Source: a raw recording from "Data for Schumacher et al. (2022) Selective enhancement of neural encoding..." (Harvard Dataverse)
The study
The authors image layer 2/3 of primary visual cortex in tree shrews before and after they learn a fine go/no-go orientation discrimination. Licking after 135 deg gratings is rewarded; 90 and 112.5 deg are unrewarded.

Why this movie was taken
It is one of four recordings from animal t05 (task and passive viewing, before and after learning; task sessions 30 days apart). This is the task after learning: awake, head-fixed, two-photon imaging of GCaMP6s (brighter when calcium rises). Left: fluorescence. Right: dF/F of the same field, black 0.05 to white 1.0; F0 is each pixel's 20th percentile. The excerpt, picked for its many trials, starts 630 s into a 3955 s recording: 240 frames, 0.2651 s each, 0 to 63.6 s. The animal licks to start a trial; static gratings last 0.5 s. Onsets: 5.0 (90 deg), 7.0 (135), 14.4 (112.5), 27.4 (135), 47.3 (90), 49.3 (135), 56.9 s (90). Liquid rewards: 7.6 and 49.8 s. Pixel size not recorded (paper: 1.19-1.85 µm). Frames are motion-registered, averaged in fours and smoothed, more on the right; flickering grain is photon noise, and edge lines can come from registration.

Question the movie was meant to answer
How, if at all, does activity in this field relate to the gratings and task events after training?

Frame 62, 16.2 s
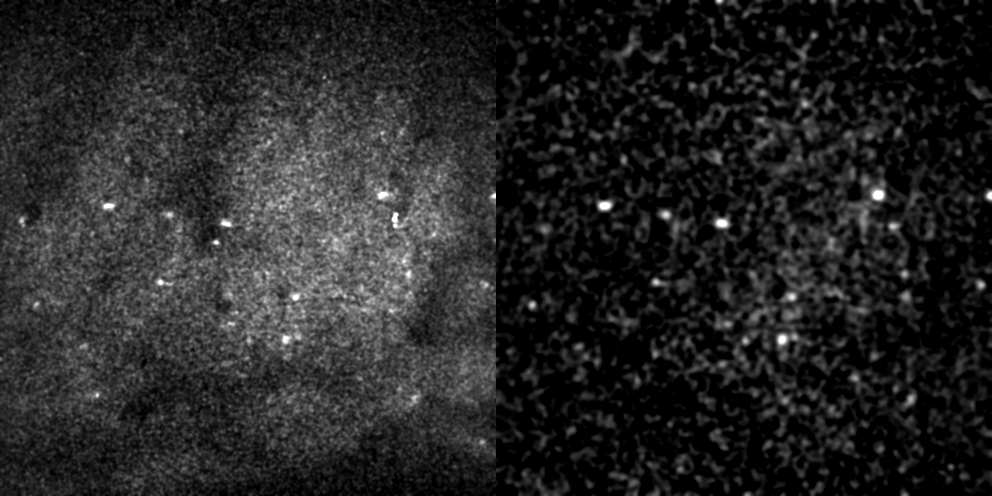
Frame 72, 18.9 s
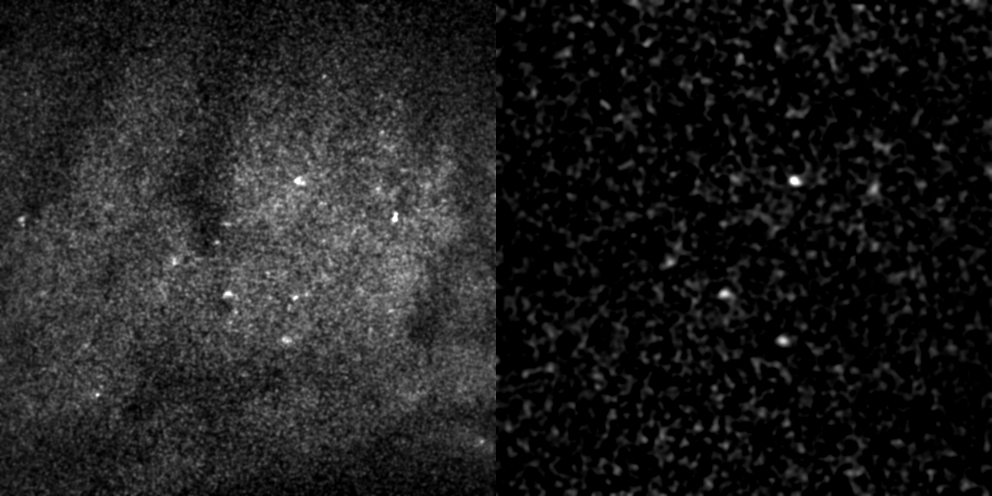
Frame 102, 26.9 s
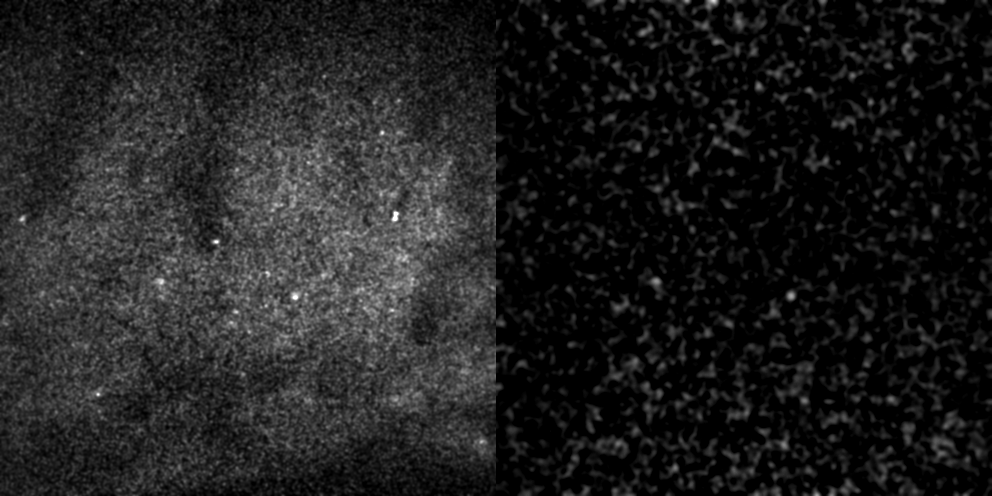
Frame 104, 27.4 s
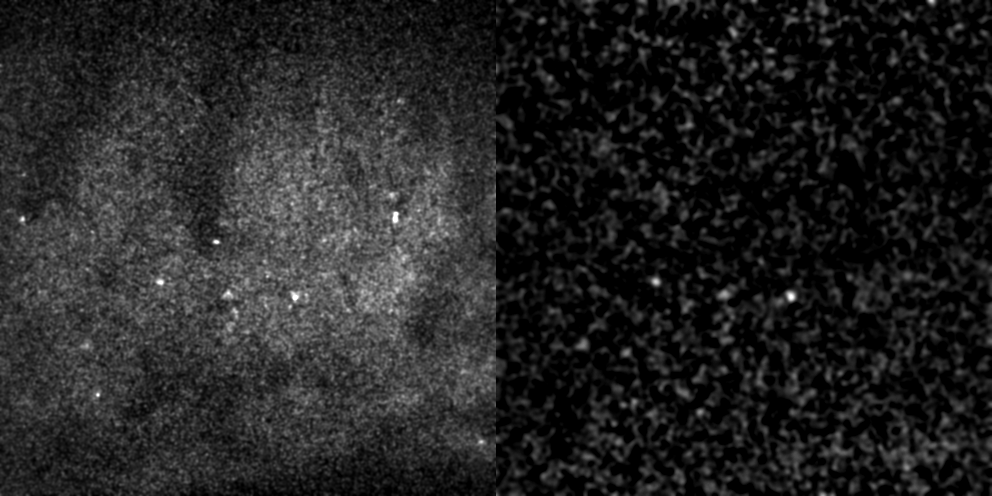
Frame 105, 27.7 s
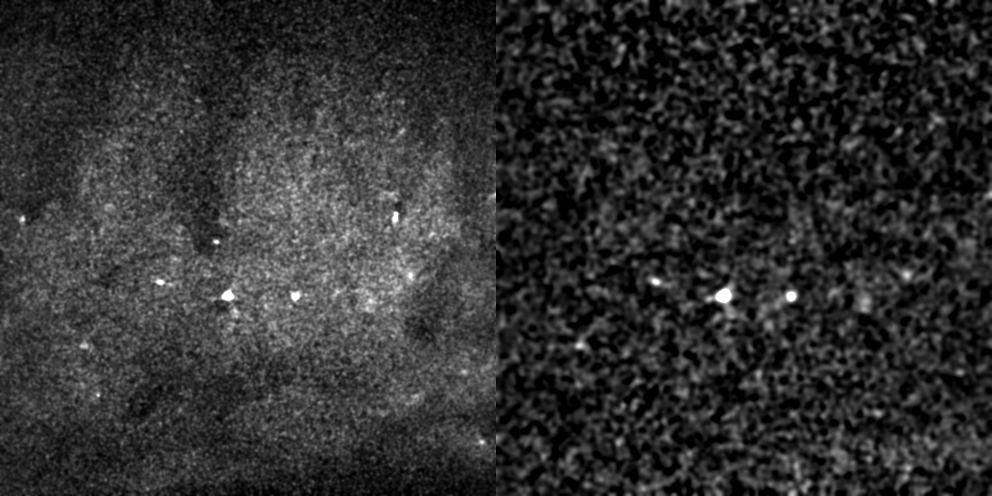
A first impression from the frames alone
The late firing after the three unrewarded sequences is a multi-cell motif, not just a pair. Seen in frames: 16.2, 28.7-29.0 and 59.9-60.1 s show nearly the same constellation. The lower and far-side cells light up with the vessel-side cell, the left 90 deg cell, a faint spot just beside the steady bright spot and a spot at the field edge. The notes stress only the lower and far-side pair. The gratings before these three times were 112.5, 135 and 90 deg, so the motif is not a simple orientation response. Some members (vessel-side, edge spot) also appear after rewarded gratings, while the lower and far-side cells do not. Inference: a reusable recurrent assembly recruited about 1-3 s after onset, perhaps by outcome, movement or an internal state.

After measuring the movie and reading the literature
Two paired neurons fire as a trial ends
Two neurons in one tree shrew's visual cortex fired together after the last grating in 7 of 9 sequences and in none of 5 pauses before another grating, with several less specific cells joining in; after training they fired only when no reward came (3 of 3 against 0 of 2), but 30 days earlier they had also fired in all 3 rewarded sequences.

The comparison that would decide the cause, all trials against licks, eye and pupil, cannot be run here, and the one outcome test that could be run went against the first reader's contrast. What is seen is firm; why it happens is untested.

After training, six spots are on together in 3 of 3 unrewarded and 0 of 2 rewarded sequences, at four thresholds. Shifted traces almost never do this. The pattern is more than a pair: leaving out the lower and far-side cells, the 14.4 s pattern still matches the other unrewarded ones at 0.65 and 0.68, against about 0.3 for rewarded ones and 0.2 for shuffled identities. But it is not a clean unit. The other four cells respond after rewarded gratings and fire with no grating near, and some templates match rewarded or inter-trial moments well. The lower and far-side cells are the only strongly coupled pair among 80 active spots.

In the session 30 days earlier all six sites are re-found. The same pair fires there in 3 of 3 rewarded sequences and in the unrewarded one, so it is not a fixed no-reward signal. Across both movies it fires after the last grating in 7 of 9 sequences and in 0 of 5 gaps before another grating (p = 0.02). That grouping was made after looking and its windows were unequal; with equal 2 s windows it is 6 of 9 (p = 0.03) for one cell and 5 of 9 (p = 0.09) for the other. The far-side cell also fired once outside any trial.

The likeliest cause is an event near the sequence end, such as licking, gaze, arousal or a screen change. In the two unrewarded S- sequences the pair rose before a second grating was due, as a response by the animal would predict. Licking alone fails to explain the silence in the two rewarded sequences after training; whether training brought that about rests on those two. Recurrence cannot be told from shared input.

Processing is an unlikely source: shifts stay within half a pixel, the pair shows in raw fluorescence and sits 174 px apart. Averaging to 0.27 s with temporal smoothing hides firing order and blurs onsets; saturation hides peak sizes; the edge spot is clipped. Excerpting matters most: each movie is about one minute of an hour, picked for many trials, so proportions may not hold.

The nearest paper opened reports V1 activity suppressed more on rewarded licks in mice. New here is only the tracked pair in one animal. The source paper could not be read.

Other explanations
1. Fixed error or no-reward signal in these cells: after training 3/3 unrewarded and 0/2 rewarded (exact chance 1 in 10); before training the pair fired in 3/3 rewarded sequences, and the post-training unrewarded pattern matched those rewarded moments (r 0.65, 0.74, 0.43) better than the rewarded pattern did (0.01, 0.23, 0.14). Below 5%.
2. Learning changed the pair from firing at every sequence end to firing only without reward: fits all nine sequences, but the change rests on 2 rewarded sequences after training. Overlaps with the best explanation. About 15%.
3. A recurrent assembly with fixed membership: supported by L-F coupling (0.94, and 0.87 before) and by shared patterns beyond the pair; against it, F lagged L by 1.9 s after the 28.4 s grating, and V, D, B and E fire separately. Co-activity cannot tell recurrence from shared input. About 10%.
4. Orientation or delayed sensory response: the pair fires after 90, 112.5 and 135 deg and fails after two 135 deg gratings of the same session. Below 5%. An unlisted visual event stays inside the best explanation.
5. Motion, registration, display or neuropil: below 2% for L and F; higher for the clipped edge spot.
6. Chance overlap of busy cells: rejected for all six; for V, D, B and E alone only weakly after training (p = 0.023) and more firmly before (p = 0.005).

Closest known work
Nearest: PMC13752079 (passages opened). Mouse visual cortex units modulated by reward, hit versus miss; suppression dominates in V1 (86%) and is deeper on rewarded than unrewarded licks. Same: less V1 activity around a rewarded response. Differs: mouse, Neuropixels, large sample, no identified cells compared across learning. What is left as new is one small case: two cells of one tree shrew, re-found 30 days apart, firing near the sequence end, with an apparent change at rewarded ends (3/3 to 0/2).
PMC9247711 (passages opened): frontal axons in mouse V1 follow licking, modulated by reward; eye movements accompany licking. Differs: axons, not local cells.
PMC13684700 (passages opened): mouse layer 2/3 orientation go/no-go; trained activity outlasts the stimulus; orofacial movement discussed as a driver. Differs: population geometry, no sequence-end pair.
PMC7237886 (passages opened): reward pairing enhances stimulus responses in layer 2/3; loosely related.
PMC7973048, PMC6137817 (abstracts only): reward-timing activity and reward-location responses in V1.

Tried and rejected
- Exclusive to unrewarded sequences: rejected, the pair fired in 3 of 3 rewarded sequences in the earlier session.
- 'Just a pair': rejected. With the pair removed, unrewarded patterns still resemble each other (0.65, 0.68), and V, D, B, E co-occur beyond the permutation null in both movies (p 0.023, 0.005).
- A distinct six-cell unit: not supported. The 16.2 s template also matches 45.9 s, long after any grating (0.46), and 49.8 s (0.41); without L and F the 28.6 s template matches the rewarded 8.7 s frame (0.72) better than 17.2 s (0.65) or 59.9 s (0.58).
- Outcome split: 14 of 30 late-active spots were higher in all three unrewarded sequences than in both rewarded, against 0-3 for other splits; 5 with a stricter margin, against 0-1. Chosen after looking, and the nine weaker spots did not repeat it before training.
- Fixed 1-3 s latency: rejected by 0.44 s.
- Image shifts as cause: too small (0.5 px at most), though one of the larger shifts falls at 59.4 s.
- Could not be run: lick, eye, pupil, outcome-label and whole-session tests; passive movie.

